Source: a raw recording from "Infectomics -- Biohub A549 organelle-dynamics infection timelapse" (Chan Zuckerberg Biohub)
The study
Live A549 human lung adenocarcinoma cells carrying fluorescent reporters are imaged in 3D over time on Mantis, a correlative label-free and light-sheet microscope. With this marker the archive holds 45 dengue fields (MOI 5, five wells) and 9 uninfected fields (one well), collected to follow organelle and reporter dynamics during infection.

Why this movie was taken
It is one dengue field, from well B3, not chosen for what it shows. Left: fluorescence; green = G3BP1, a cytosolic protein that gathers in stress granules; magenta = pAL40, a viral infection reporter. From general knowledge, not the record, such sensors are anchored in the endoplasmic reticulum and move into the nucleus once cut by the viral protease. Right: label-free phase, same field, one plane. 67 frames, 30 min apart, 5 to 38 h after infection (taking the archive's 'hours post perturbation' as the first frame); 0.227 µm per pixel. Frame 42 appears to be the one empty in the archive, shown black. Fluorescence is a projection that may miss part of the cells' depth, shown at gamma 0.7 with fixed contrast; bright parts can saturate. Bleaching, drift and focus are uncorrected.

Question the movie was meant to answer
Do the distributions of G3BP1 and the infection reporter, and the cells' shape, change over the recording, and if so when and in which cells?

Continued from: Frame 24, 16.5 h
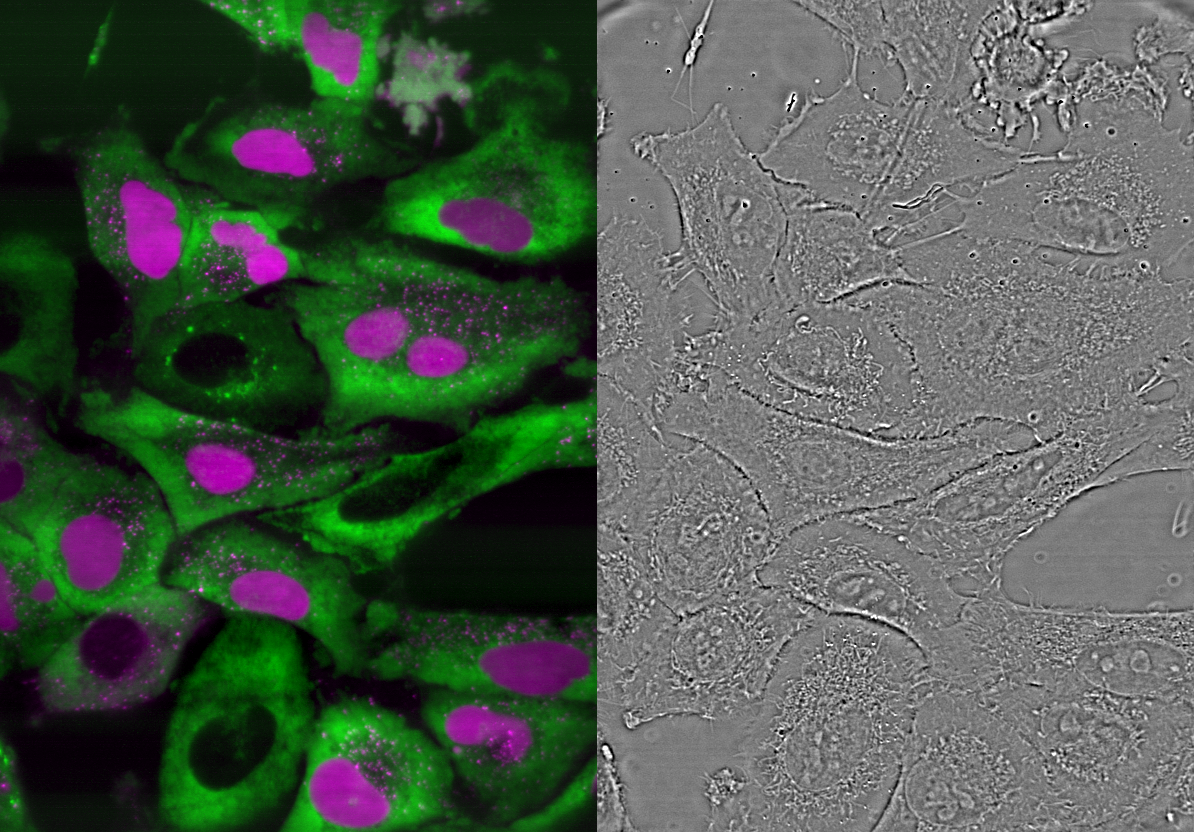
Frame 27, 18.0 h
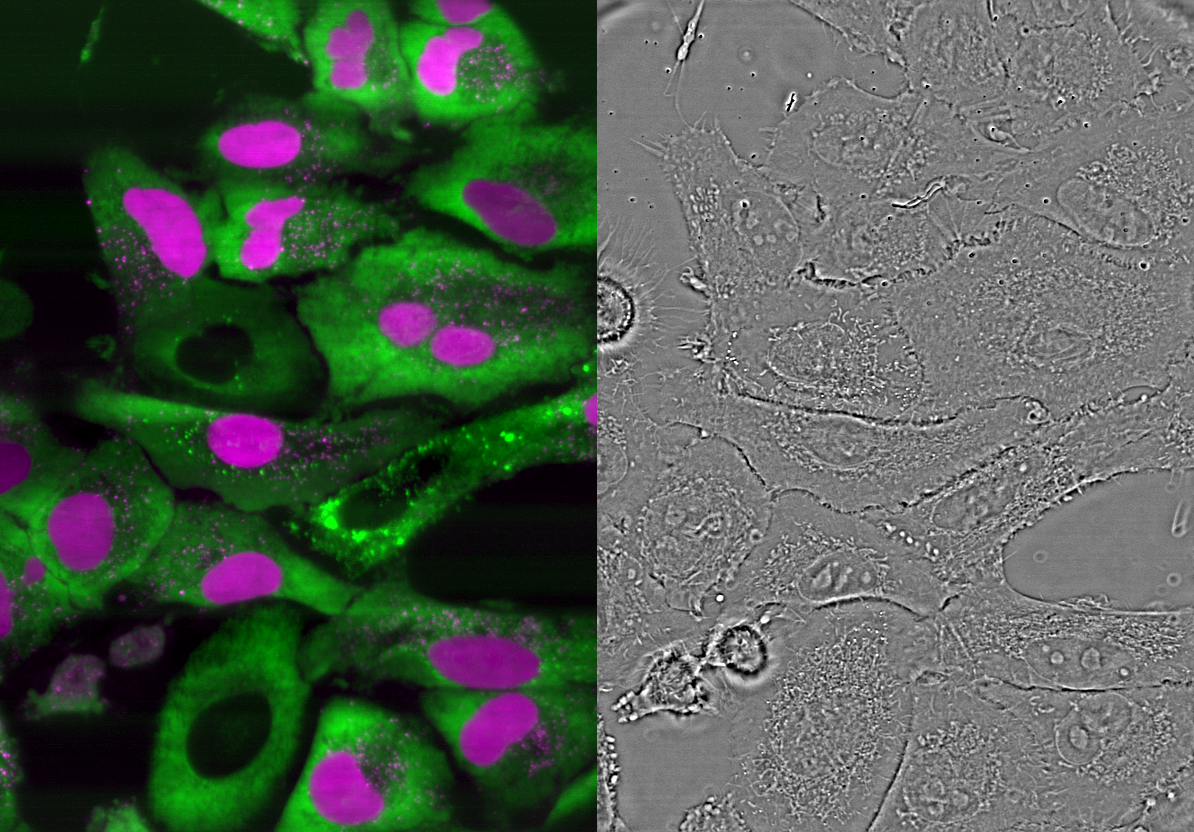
Stress granule assembly has started in two more cells while it wanes in the first. The bright-G3BP1 cell, with little pAL40, went from largely smooth to studded with foci by 17.0 h; some are large by 18.0 h. The adjoining elongated cell formed small foci by 17.5 h and keeps some, making it the first granule-bearing cell here with strong nuclear pAL40. Staggered onsets suggest each cell crosses its own threshold, perhaps through PKR sensing viral RNA, though signalling between neighbours is possible. In the first cell, most foci are gone by 17.5 h, about 2.5 h after they formed, and diffuse G3BP1 rises, so G3BP1 is probably returning to the cytosol as translation recovers.

The blebbing top cell respread by 17.0 h with pAL40 back in its nucleus, favouring division over death. The cell with the dim lower-left nucleus rounded by 17.5 h and became two bodies by 18.0 h, probably dividing, so cycling continues without obvious nuclear reporter too.

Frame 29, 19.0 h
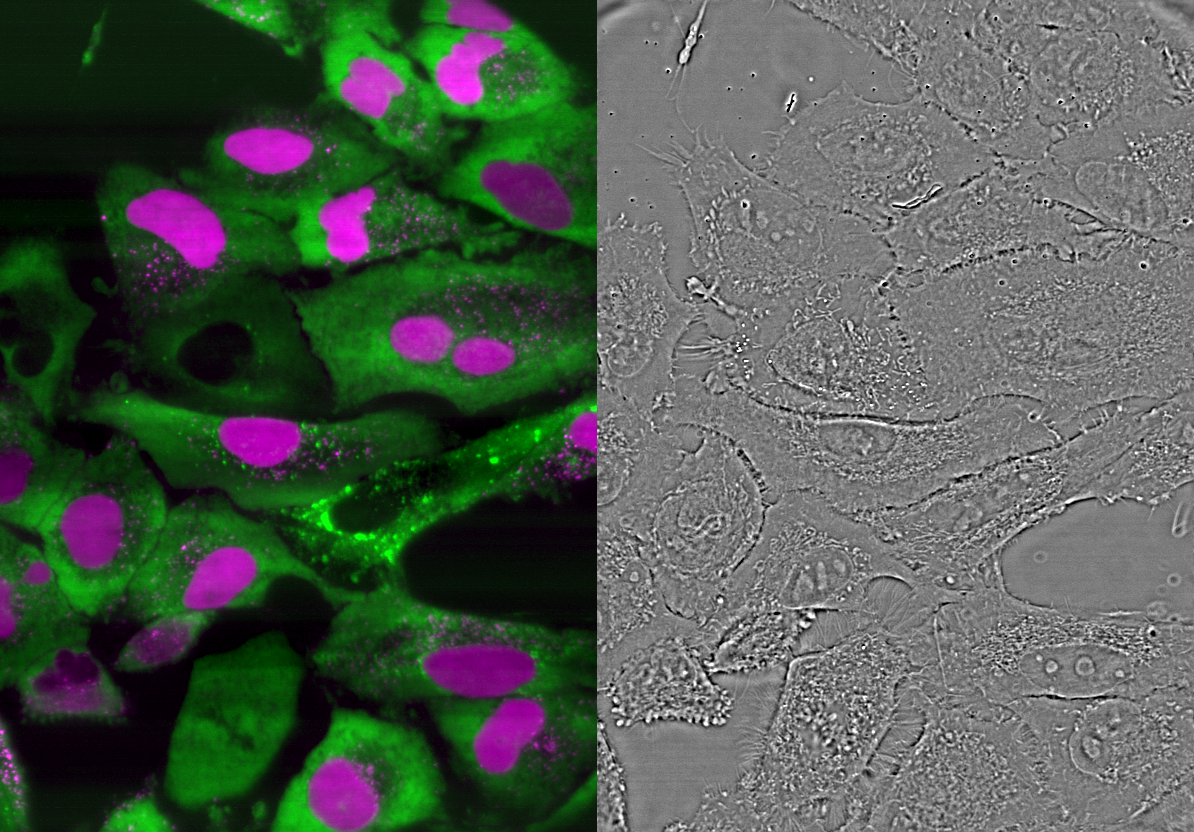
The cell cycle continues in cells with little nuclear pAL40, while the stress granule response stays confined to a few cells. The bright lower cell, which carries almost no reporter, is probably entering mitosis. It still had a G3BP1-free nucleus at 18.5 h, but by 19.0 h it has contracted on retraction fibres and G3BP1 fills the former nuclear space, as expected once the nuclear envelope breaks down. It has no granules.

The two bodies from the dim lower-left cell have respread, supporting division. In one, pAL40 surrounds a dark, lobed nucleus instead of refilling it as in the earlier daughters, so its reporter is probably still uncleaved; nuclear re-entry after mitosis is therefore not automatic. The rounded cell at the left edge has also spread, perhaps after dividing out of view.

The first granule-bearing cell has lost most remaining foci, consistent with disassembly. The bright-G3BP1 cell and its elongated neighbour keep theirs, some large in the former and small around the nucleus in the latter. The large central cell remains granule-free despite its reporter-filled nuclei.

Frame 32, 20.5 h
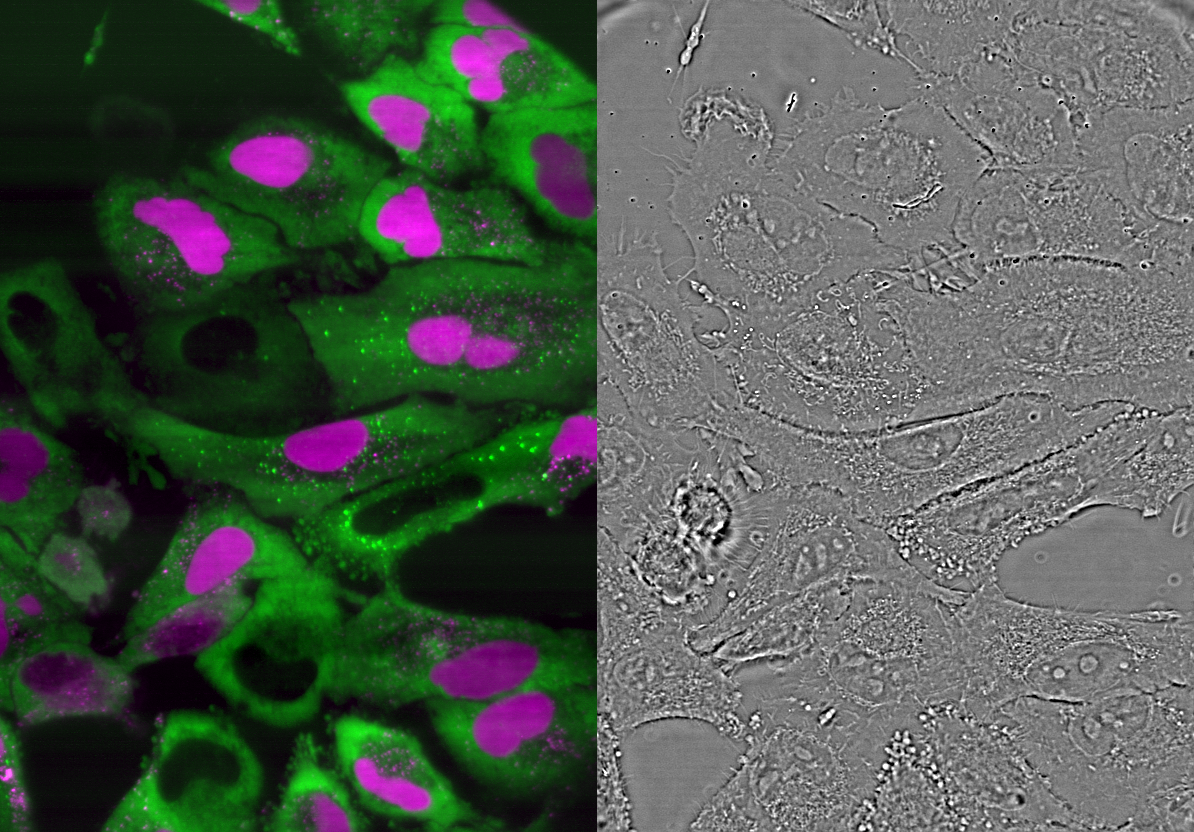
The large central cell has now started assembling probable stress granules, after hours of accumulating nuclear pAL40. Its G3BP1 was smooth at 19.5 h, faintly mottled at 20.0 h and gathered into many small, scattered foci by 20.5 h, while its two nuclei brightened further. This order would fit viral protein synthesis preceding the host's translation arrest, but the long, variable lag shows that protease reporting alone does not set granule timing. The elongated cell keeps its small foci. The bright-G3BP1 cell does too, although some rounded bodies at its end match knobs in phase and are probably blebs.

Division continues alongside this response. The bright lower cell became two daughters by 19.5 h, confirming mitosis; their nuclei exclude G3BP1 and show little pAL40. A reporter-bearing cell near the bottom rounded at 19.5 h, split by 20.0 h and regained nuclear pAL40 by 20.5 h. The cell that was rounded and blebbed at 5 h, since spread and filled with nuclear pAL40, rounded at 20.0 h and became two blebbing bodies by 20.5 h, probably daughters, so early blebbing marked neither death nor exit from the cell cycle.

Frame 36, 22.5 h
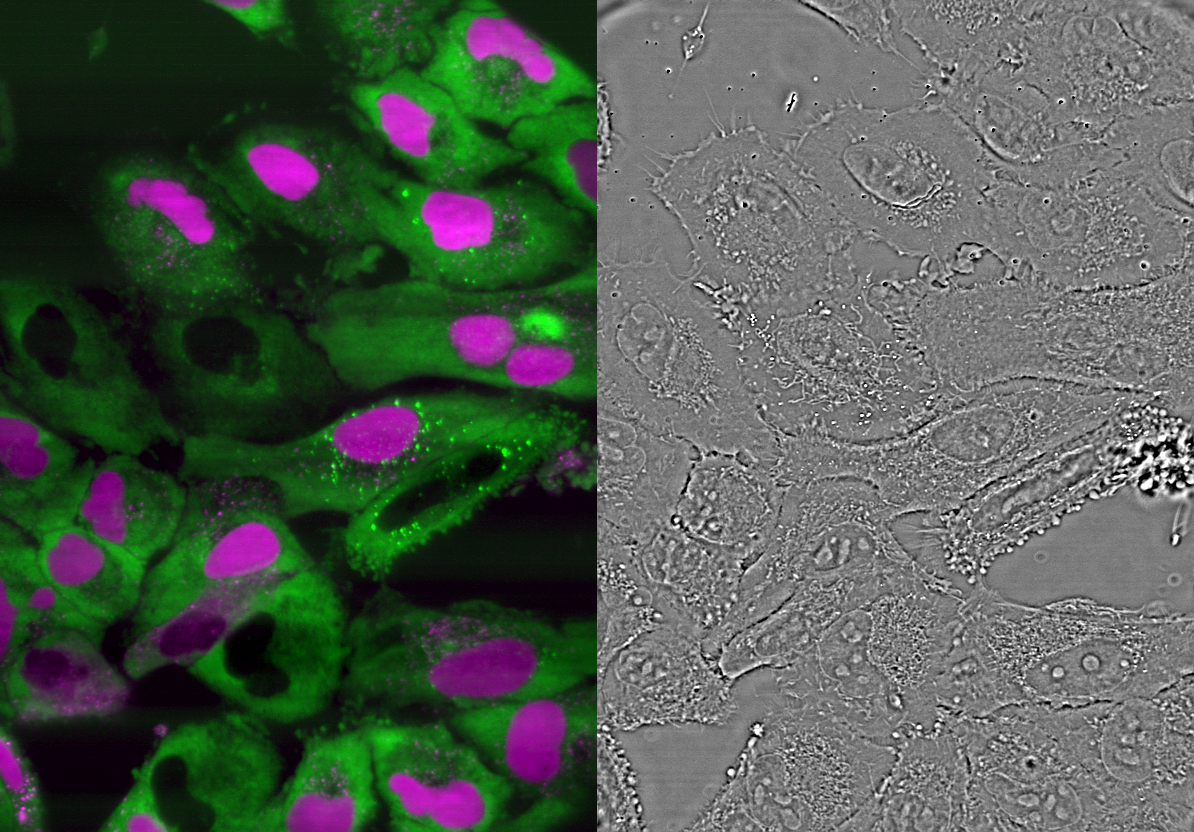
The large central cell is reorganising its G3BP1 from scattered stress granules into one juxtanuclear mass. Its foci drew toward the nuclei by 21.5 h and had nearly vanished by 22.5 h, while a faint patch beside the nuclei, first clear at 21.5 h, grew compact and bright. Transport and fusion of granules could do this, but so could G3BP1 returning to the cytosol while a separate pool collects at perinuclear ER, where dengue replicates in other work. A local thickening seems less likely to give such a sharp rise.

In the elongated cell, foci cluster around the nucleus but stay separate. The nuclear-pAL40 cell above the central one forms its first foci at 22.5 h, so onsets remain staggered. The bright-G3BP1 cell keeps its granules while contracting and blebbing.

The lower-left bodies respread with nuclear pAL40 from 21.0 h, confirming division. A nuclear-pAL40 cell at the right edge abruptly rounds and blebs at 22.5 h; death or mitosis remains open.

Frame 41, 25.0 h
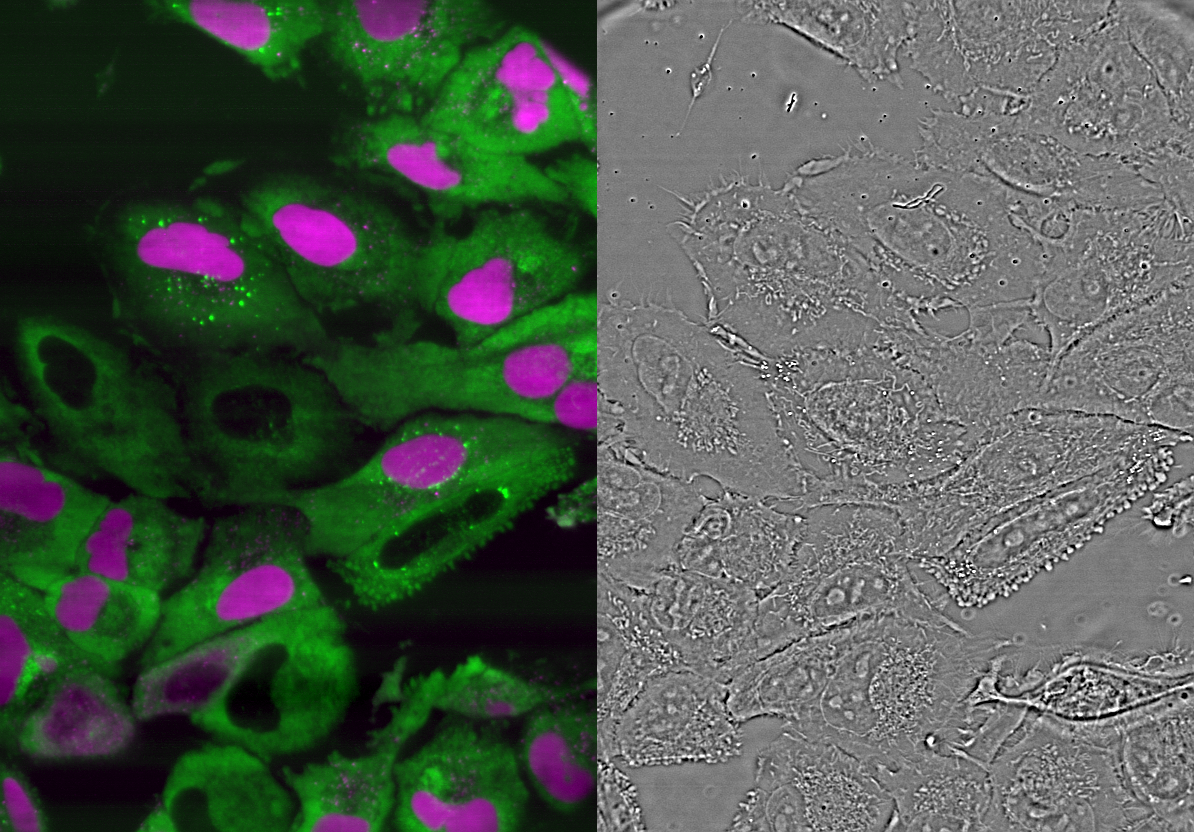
G3BP1 reorganisation has repeated in two more cells, while another neighbour begins assembling granules. In the nuclear-pAL40 cell above the large central one, foci thinned after 22.5 h as a patch formed in a hollow of the nucleus by 23.5 h; the patch faded from 24.5 h. The lower-right nuclear-pAL40 cell gained a patch against its nucleus from 23.0 h, without obvious foci first. The recurrence suggests a shared process, perhaps G3BP1 gathering at the centrosome or perinuclear ER. The central cell's mass stayed bright until 24.0 h and dimmed by 24.5 h as it neared the frame edge, so such patches may be short-lived. One daughter of the upper spread cell formed foci from 23.0 h, larger by 25.0 h, while its sister stays smooth, so shared ancestry does not fix timing. Foci wane in the elongated and bright-G3BP1 cells.

The lower-right cell then collapsed: spread until 24.0 h, it blebbed violently by 24.5 h and was a shrunken spindle with little pAL40 by 25.0 h. Virus-induced death is likely, though no definitive breakdown is visible. The right-edge blebbing cell shrank onto retraction fibres while slipping out of view, so its fate is open.

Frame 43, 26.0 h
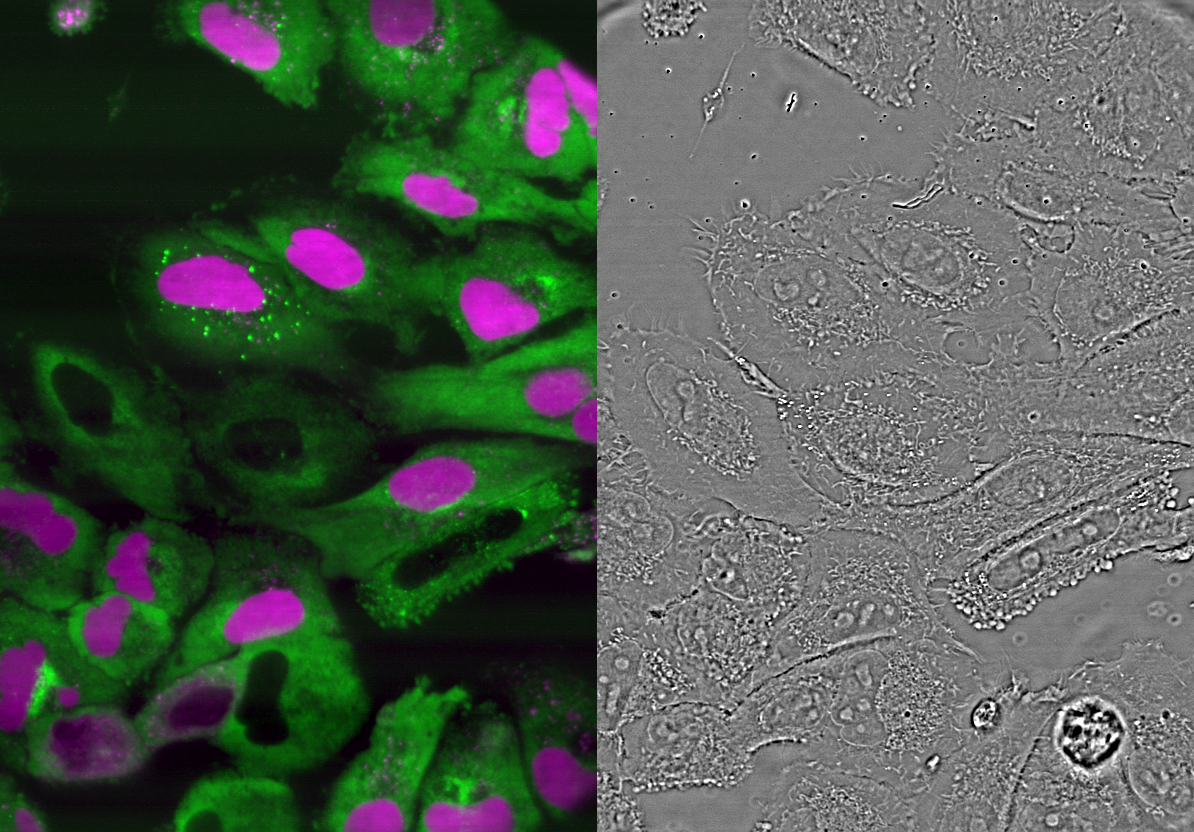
The G3BP1 response is shifting from scattered granules toward juxtanuclear patches, now in several reporter-positive cells. In the right-hand cell below the upper-right group, a faint patch beside the nuclear pAL40 at 25.0 h has brightened into an irregular, grainy mass. Similar bright patches lie against nuclei in the far-left cell and a bottom cell. These irregular patches do not resemble round stress granules; G3BP1 may be collecting at perinuclear, virus-remodelled ER or near the centrosome, although no ER or viral marker tests this.

The elongated cell has lost nearly all its foci while its nucleus stays pAL40-filled, so granules can dissolve without the reporter signal reversing. The bright-G3BP1 cell keeps a few at its nuclear tip. The upper daughter keeps many, and its sister remains smooth, so granule timing is still cell-specific.

The collapsed lower-right spindle has become a dense, vacuolated ball with a separate fragment-like body nearby and little fluorescence in the projection, strengthening the case for death.

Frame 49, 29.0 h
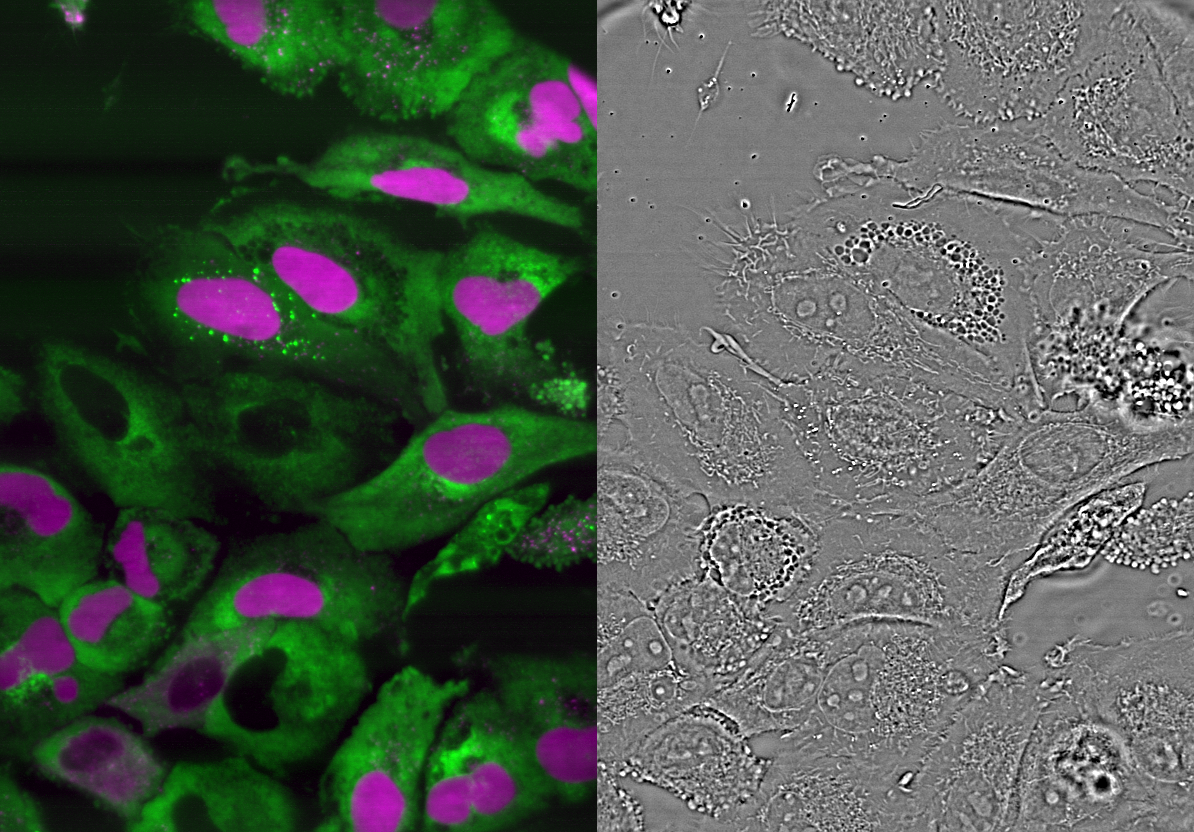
Two cells that had mounted granule responses have now collapsed, probably dying. The bright-G3BP1 cell, spread at 26.5 h, was a blebbing clump by 27.0 h and then a vacuolated spindle with no recognisable nucleus. It carried little pAL40, so this cell's infection cannot be read. The large central cell, now at the right edge and free of foci since 22.5 h, formed a second, fainter set at 26.5 h that was gone by 27.5 h. In hepatoma cells dengue is reported to induce a few sporadic, oscillating stress granules [PMC5225315], so translation may be stalling and recovering here too. By 28.0 h the cell had burst into blebs around a small, condensed pAL40 body, which disappeared by 28.5 h. Apoptosis would fit, but nothing here tests caspases or membrane rupture.

Spread cells also swell with large perinuclear vacuoles: the lower central cell from 27.0 h, cleared by 29.0 h, and the smooth-G3BP1 sister by 28.5 h. Such rapid reversal suggests swollen endosomes, macropinosomes or ER rather than committed death. The granule-bearing sister keeps its foci, while the elongated cell gains a juxtanuclear G3BP1 crescent from 27.0 h.

